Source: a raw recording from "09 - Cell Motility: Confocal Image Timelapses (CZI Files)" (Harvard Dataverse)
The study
Live cells with a constitutive red reporter were imaged hourly in hydrogels (3D culture inferred) under Control, Stiff and CondMed conditions, inferred to mean untreated, gel stiffening and conditioned medium. Each has three gels with three fields per gel, in four sessions. Species, cell type and gel composition are not stated.

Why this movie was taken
It is one of many raw recordings for cell tracking; nobody chose it for what it shows. CondMed, gel 2, field 2; treatment timing and dose unknown. Both panels show one 639 µm field (10x, 1.07 µm/pixel). Left, grey: red reporter, maximum projection of 27 planes, nominal step 5.67 µm. Right: the same signal in red over middle-plane brightfield, used to track gel drift. Ten frames, 1 h apart, labelled 65-74 h (possibly up to 1 h earlier; hour 0 undefined). Drift in xy and focus is uncorrected: shared motion is gel or stage drift, and brightness can change as cells enter or leave the imaged depth. Brightfield also shows objects outside that depth. The brightest parts saturate. Large round outlines are unidentified.

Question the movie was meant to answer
Do individual cells move or change shape over these hours, beyond any motion shared by the whole field?

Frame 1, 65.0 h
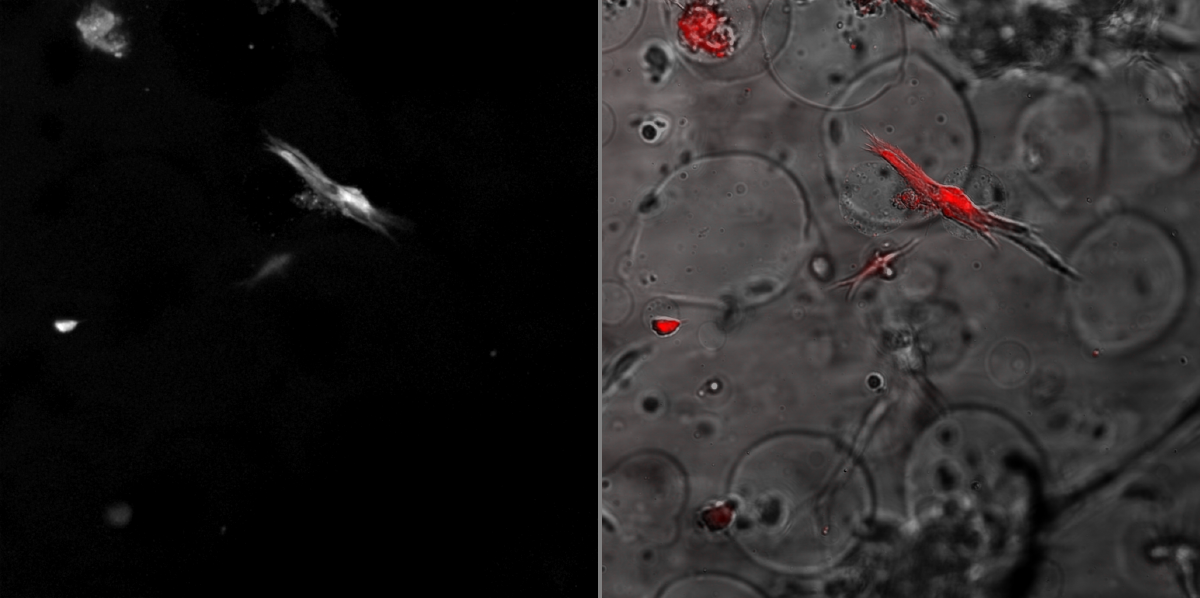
The system is a sparse population of living cells, each making a red reporter constitutively, inside what is probably a 3D hydrogel. In other 3D cultures, mesenchymal cells move by extending actin-rich protrusions, gripping the matrix through integrins and pulling the body forward, and they need pores or local matrix breakdown to make room. Conditioned medium could alter this through secreted growth factors, cytokines or proteases. The hourly frames test whether individual cells move or reshape independently of gel drift.

At 65 h the cells are in contrasting states. The largest labelled structure is strongly elongated, its reporter spanning about 180 µm and splitting into fine, roughly parallel extensions at both ends, which suggests firm adhesion and tension along one axis. It may be more than one cell. In brightfield a sharp, nearly unlabelled tail continues toward a large round outline; this could be a thin process holding little reporter or an unlabelled neighbour. Granular, reporter-containing material beside its middle could be blebs, fragments or another cell. A smaller, dimmer spindle lies nearby, while a compact bright body and two rounded, granular ones lack long processes, so they may be poorly spread or dying. One frame cannot show which cells are migrating.

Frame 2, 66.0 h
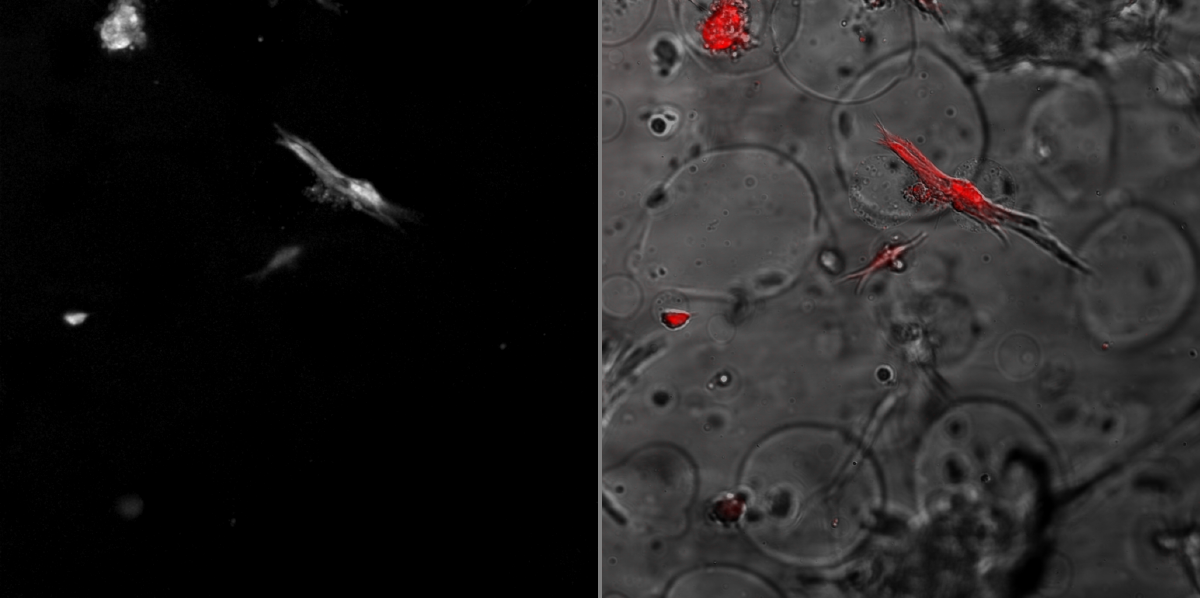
Most cells here hold their positions. The long cell, the dim spindle and the compact body all shift about 13 µm in the same direction as the round outlines and small specks, so gel or stage drift accounts for nearly all of their displacement. Relative to its surroundings the long cell neither advances nor retracts clearly: both ends stay splayed, and its poorly labelled tail still reaches the neighbouring outline. This fits stable adhesions at both ends with balanced contraction, though hourly sampling could miss brief protrusions. The granular material beside it stays attached with only slight rearrangement, which does not separate blebs from fragments.

The possible exception is the large rounded, granular cell at the field's edge, which shifts roughly 10-15 µm beyond the drift and changes outline. It may be rolling, blebbing or loosely held within a cavity, but its partial cropping makes active migration uncertain. The compact body dims slightly and its top looks less flat; focus drift could explain both.

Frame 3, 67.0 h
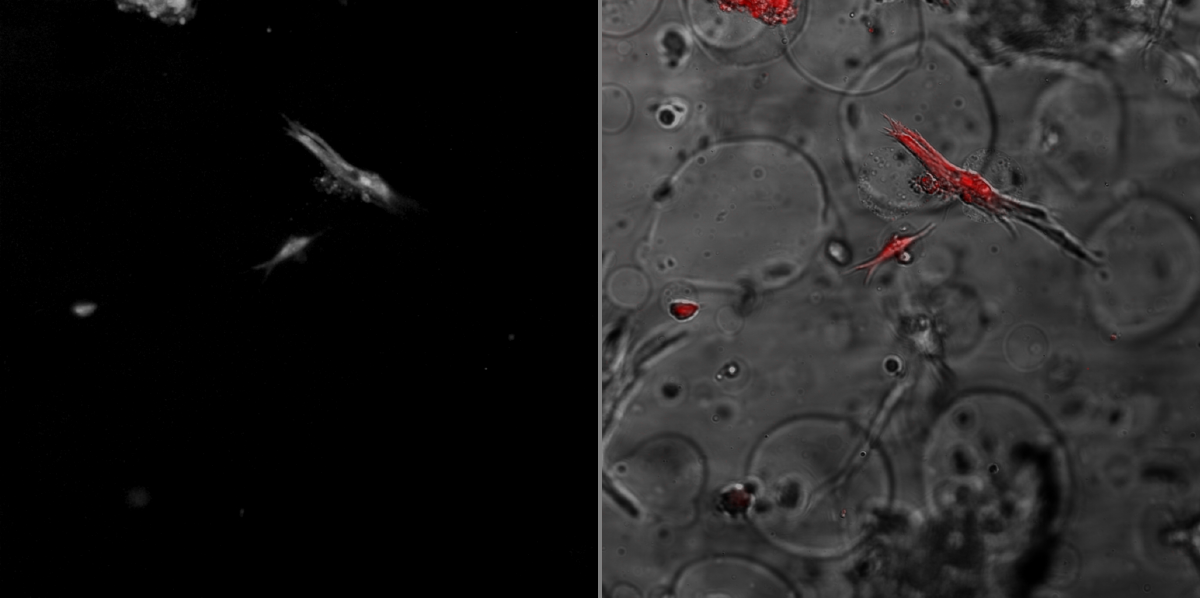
The large rounded, granular cell is now the clearest labelled mover. Its leading side travels about 40 µm beyond the shared drift of about 13 µm, toward the neighbouring outline, while its lower edge draws back about 20 µm. The round outline around it shifts only with the drift, which strengthens the earlier suspicion of independent movement. Rolling or blebbing in a loose space would fit a rounded body that lacks long protrusions, but the field edge cuts through it, so its path, full shape and viability remain uncertain.

An unlabelled strand also disappears within this hour. At 66 h it ran more than 150 µm from the field edge to the dark rim of the lower round outline; the rim and the small objects near its path remain. A taut cell process that let go and recoiled would fit, but a loose fibre cannot be excluded.

The spread cells still stay put. The long cell keeps its splayed end and dark tail, consistent with persistent anchorage. The spindle shows a forked tip at one end and a fine process at the other, but brightfield already showed both at 66 h. Because it brightens while the long cell and compact body dim, a focus shift probably explains this better than new outgrowth or changed reporter expression.

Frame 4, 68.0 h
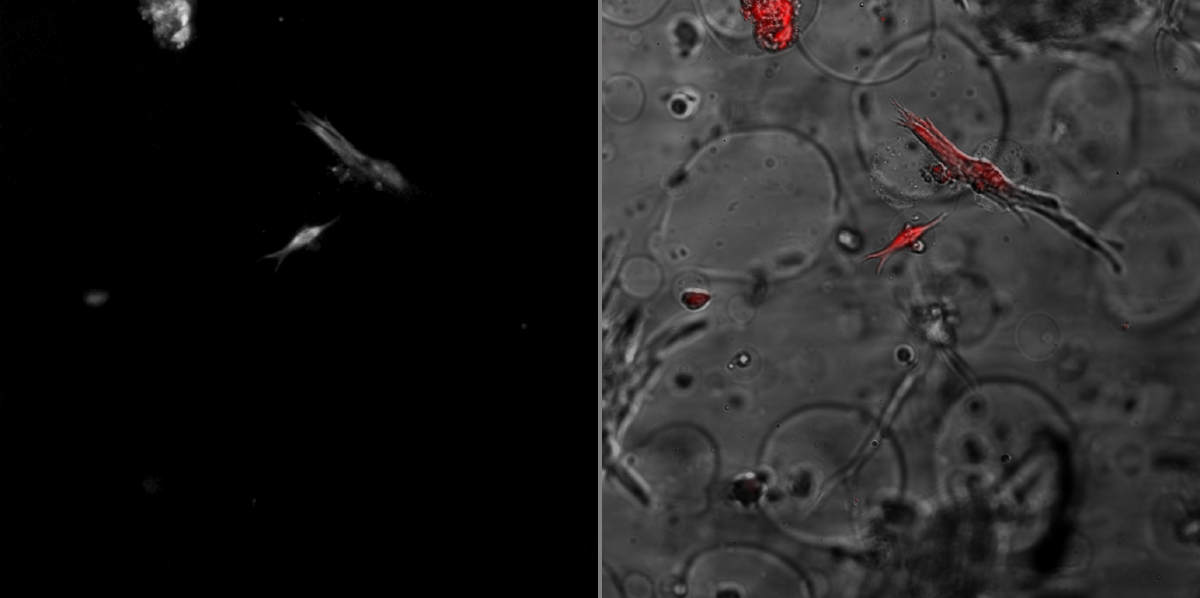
The large rounded, granular cell keeps moving independently, now clearly against the drift. The gel shifts about 17 µm, yet this cell's visible edge advances some 35 µm the opposite way relative to its surroundings, toward the far side of the round outline enclosing it. Its visible part also narrows from about 85 to 60 µm, so it may be deforming or turning as well as moving. A weakly adherent cell squeezing, blebbing or rolling within a loose space would fit, though a cluster passively turning would too, and the field edge still crops it.

An unlabelled process is also growing. From a dense, fibrous mass at the field edge, probably a group of cells, it reaches about 15 µm farther into the gel after allowing for drift, passing beneath the compact body, which rides only with the gel. Its blurred outline leaves some doubt about the exact tip.

The long cell's labelled end and the small spindle's body move only with the gel, consistent with held anchorage. The poorly labelled tail now ends farther along, roughly 10 µm beyond drift, with a thicker fork overlapping the neighbouring outline. This may be protrusion, but a faint tip was already there at 67 h. An unlabelled cell's short process below also becomes longer and sharper, so focus could explain both.

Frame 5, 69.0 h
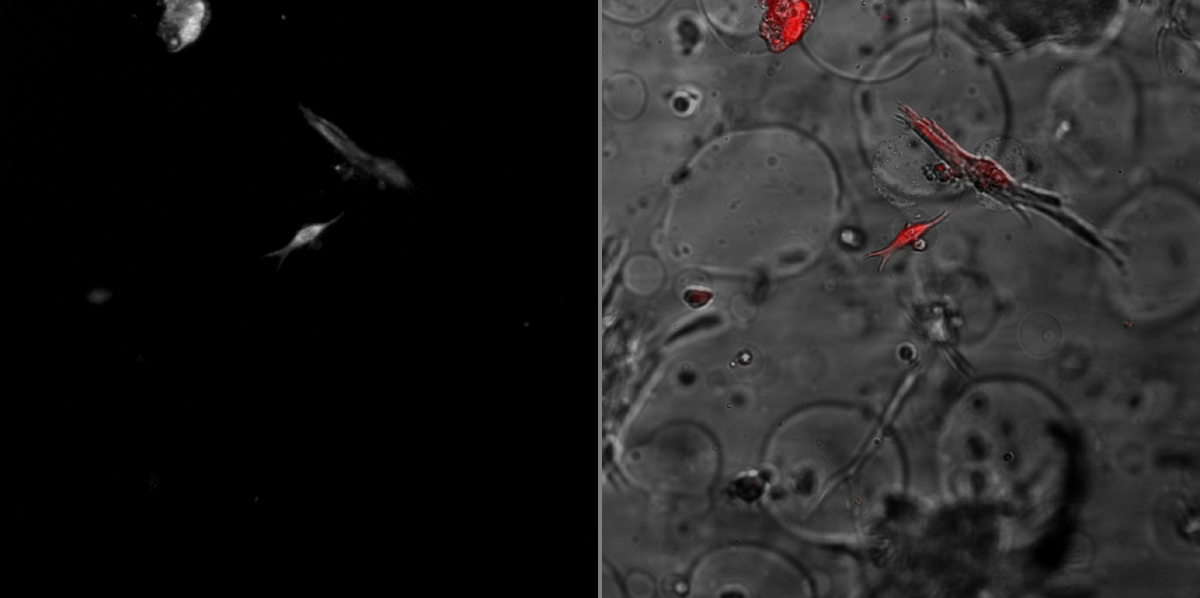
The large rounded, granular cell keeps travelling while the gel nearly stops, but it changes direction. The field shifts only about 3 µm. After advancing across its outline in the last hour, the cell now moves roughly 17 µm sideways, at about half the pace, and comes to lie against the boundary between two round outlines, while its lower edge gains only about 4 µm. Its visible width stays near 60 µm, so the earlier narrowing has largely stopped. The turn gives no evidence of persistent crawling; rolling or blebbing within a loose space remains possible.

The unlabelled process from the dense mass at the field edge extends again, by about 12 µm. Continued advance in the same direction fits outgrowth, whereas the gel and the compact body beside it barely move.

The other spread cells stay anchored. The spindle's body and opposite tip move only with the gel, and the thin outer branch of its fork looks a few micrometres shorter. The long cell's tail keeps the position it reached at 68 h, with a blurrier fork. The short process of the other unlabelled cell looks slightly shorter again, and the long cell dims, so focus drift remains a likely part of those changes.

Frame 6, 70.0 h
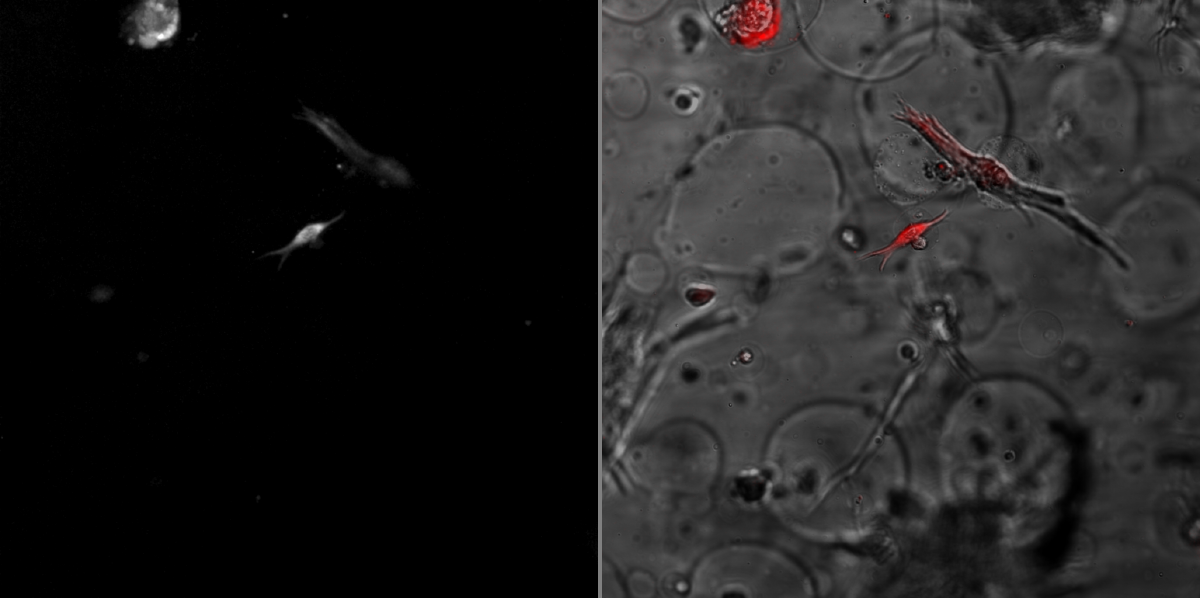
The large rounded, granular cell reverses and speeds up. While the gel shifts only about 2 µm, the cell travels roughly 35 µm sideways, away from the boundary it had reached and back across the round outline. A loosely held cell or cluster rolling, or blebbing first one way and then another inside a confined space, fits this better than directed crawling. It also looks rounder and smoother, and its lower edge now follows the curve of the outline, as if the wall limits its spread, although cropping still hides part of it.

The unlabelled process from the dense mass at the field edge gains about another 15 µm, its end now drawn out thin. This is its third successive hour of steady advance, which is hard to blame on drift.

The small spindle may be probing. The outer branch of its fork reaches roughly 8-10 µm farther than at 69 h as a faint thread, while the other branch stays put. Brightfield showed this branch about as long at 65-67 h, so it has probably shortened and regrown along the same line rather than explored new ground. The projection shows the change too, which favours real movement of the tip.

The long cell and the short process of the other unlabelled cell hold position. The long cell's further dimming again suggests focus drift.

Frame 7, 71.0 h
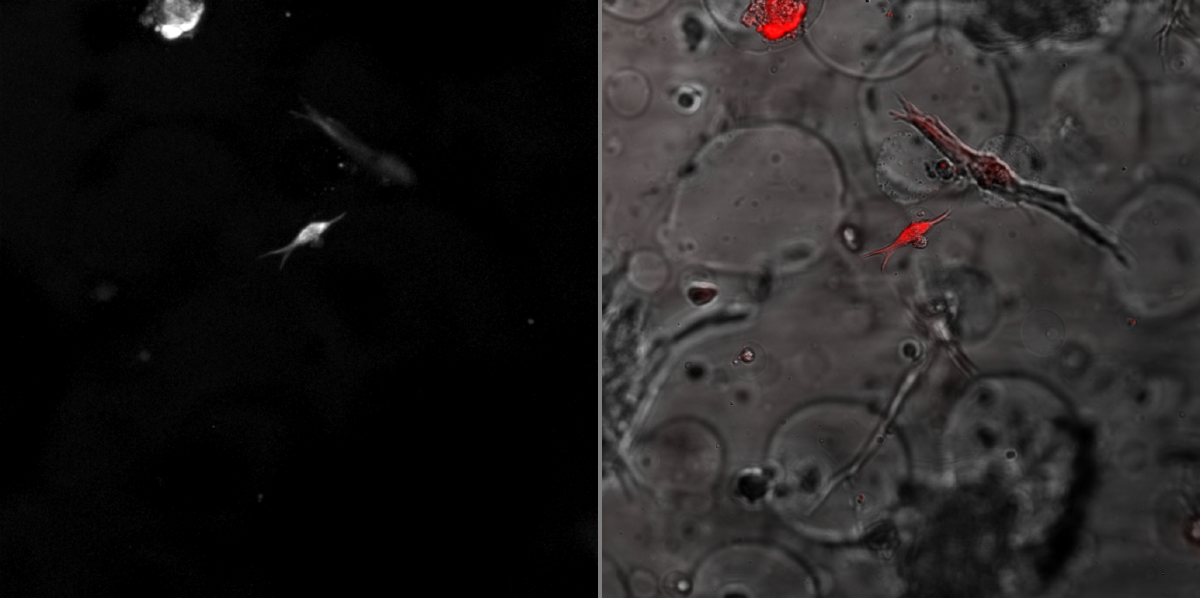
The large rounded, granular cell reverses again, moving about 20 µm beyond a 2-3 µm gel shift. It goes back toward the boundary it left at 70 h, and its lower edge turns lumpy. This back-and-forth supports confined rolling or alternating blebs over directed crawling. Its strong brightening need not mean more reporter, since the whole background also rises.

The unlabelled process from the dense mass at the field edge reaches about 10 µm farther. Relative to the gel its tip is now roughly 60 µm beyond its 66 h position, an average of about 12 µm/h. Fibroblasts in 3D collagen extend and retract processes on the spot without migrating [PMC2764386]; outgrowth of that kind fits, although this cell's type and the position of its body are unknown.

The spindle's outer branch keeps its thin tip with no further advance, which suggests a paused or anchored protrusion, while the body stays put. The long cell also holds its position, and its tail tip moves little.

Near the lower round outline, dark, blurred material now reaches roughly 20 µm farther, although the outline and the small round body inside it barely shift. Lateral drift cannot explain that. An unlabelled cell or aggregate above or below the focal plane may be moving, but debris or a focus change remains possible.

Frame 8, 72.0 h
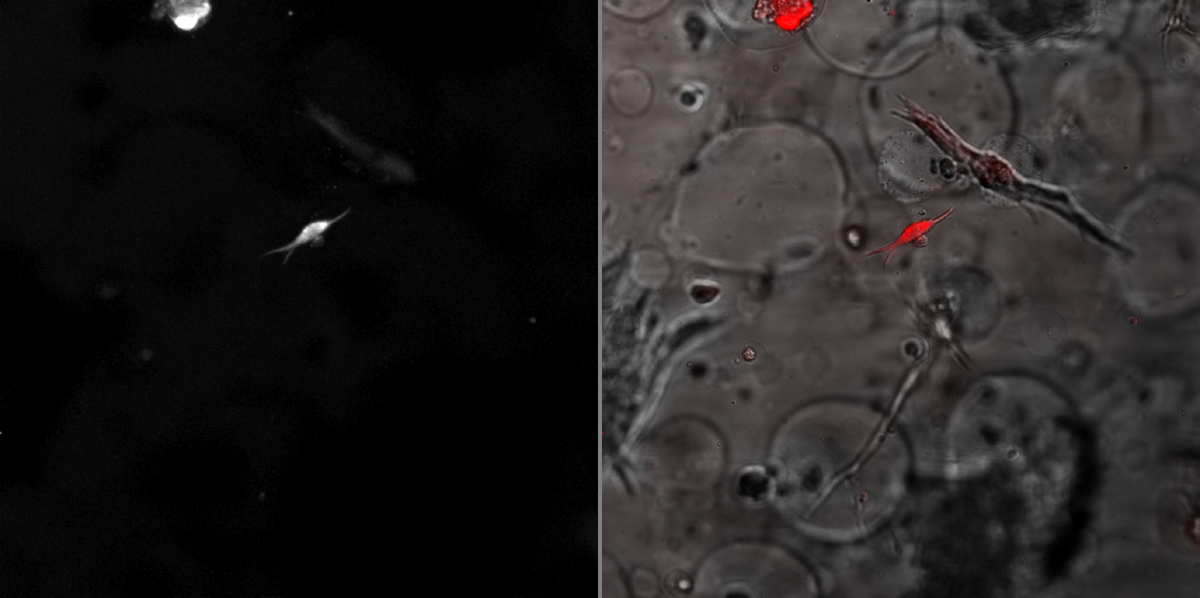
The unlabelled process from the dense mass at the field edge shortens abruptly. Its tip now ends about 30 µm back from its 71 h position after allowing for a gel shift of only about 3 µm, leaving a shorter, thicker stub. Rapid retraction after loss of a tip adhesion would fit; because two other fine tips, the long cell's tail and the other unlabelled cell's short process, also look shorter or blurred this hour, a focus change may add to the loss.

The granules beside the long cell change state. A single bright reporter spot among them disappears within this hour, while brightfield still shows compact, dark round bodies in the same place. A spot that stayed bright until 71 h and then vanished suggests rupture, release or a move out of the imaged depth rather than steady fading.

The large rounded cell keeps shifting toward the boundary between outlines, by roughly 10-15 µm, slower than the last hour and partly out of the field. It shows a bright, smooth lobe beside a dimmer one. Slow turning or blebbing in a confined space still fits, but part of its shape change is cropping.

The spindle holds position within a few micrometres. The long cell stays anchored while its reporter blurs and dims and its fine brightfield detail softens, as expected if it is leaving the imaged depth. The dark material by the lower outline advances much less.

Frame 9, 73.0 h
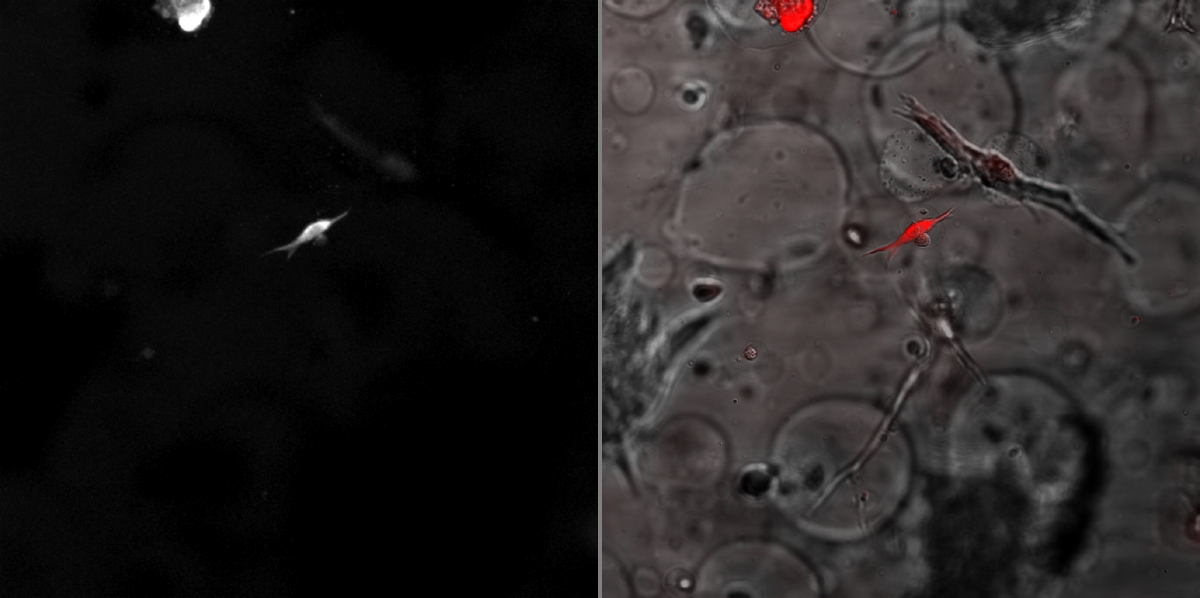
The unlabelled cell with two processes changes most this hour: its short process now ends roughly 20 µm farther out after allowing for a 2-3 µm gel shift, and overlaps the edge of the neighbouring round outline. In other cells, actin-driven protrusion probes the matrix this way while existing adhesions hold the body, and here the cell body and its long process move only with the gel. However, the long cell's tail, well away from it, also looks longer and sharper in the same hour after both had blurred at 72 h. Two distant tips changing together favour refocusing, so genuine extension is only possible.

The process at the field edge behaves differently. It does not recover with the other tips, but stays short and loses perhaps another 5 µm. Its shortening at 72 h was therefore probably a real, lasting retraction.

The large rounded cell almost stops, moving no more than about 5 µm beyond the gel, so its back-and-forth motion is intermittent. The spindle and long cell stay anchored, and the long cell's reporter dims again. The dark material by the lower outline keeps its outer edge but rearranges internally, which could reflect cellular movement or focus.

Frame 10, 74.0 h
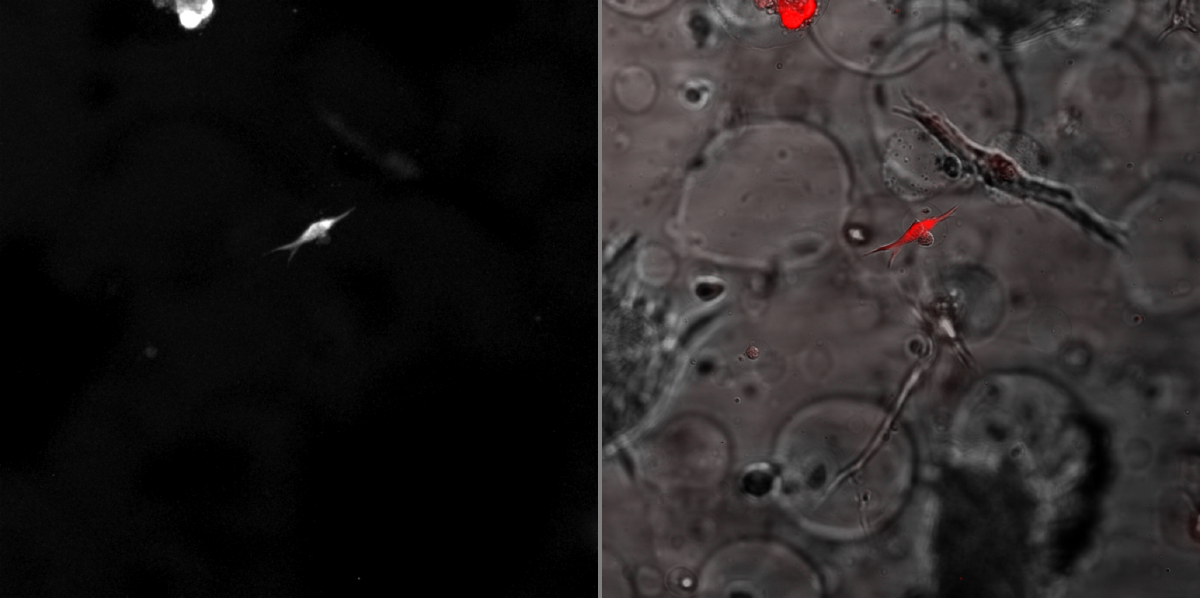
The unlabelled cell's short process now looks roughly 12 µm shorter after allowing for a gel shift of only about 3 µm, and its end is blurred and split. The long cell's tail changes in the same way, with a frayed, blurred end about 20 µm short of its 73 h position. Retraction is possible, but two separate cells losing sharp tips in the same hour, having gained them together in the hour before, points more to a shared focus shift.

The process at the field edge stays short, within a few micrometres of its 73 h position, so its retraction has lasted two hours and no regrowth has begun.

The cell bodies still move only with the gel. The spindle keeps its fork and its opposite tip within a few micrometres, which fits lasting anchorage. The large rounded cell pauses for a second hour with only a slight change in lobing, so it may be wedged against the boundary between outlines, or simply idle. Over the series it is the only labelled cell to travel clearly beyond the drift, while the spread labelled cells reshape at most at their tips.

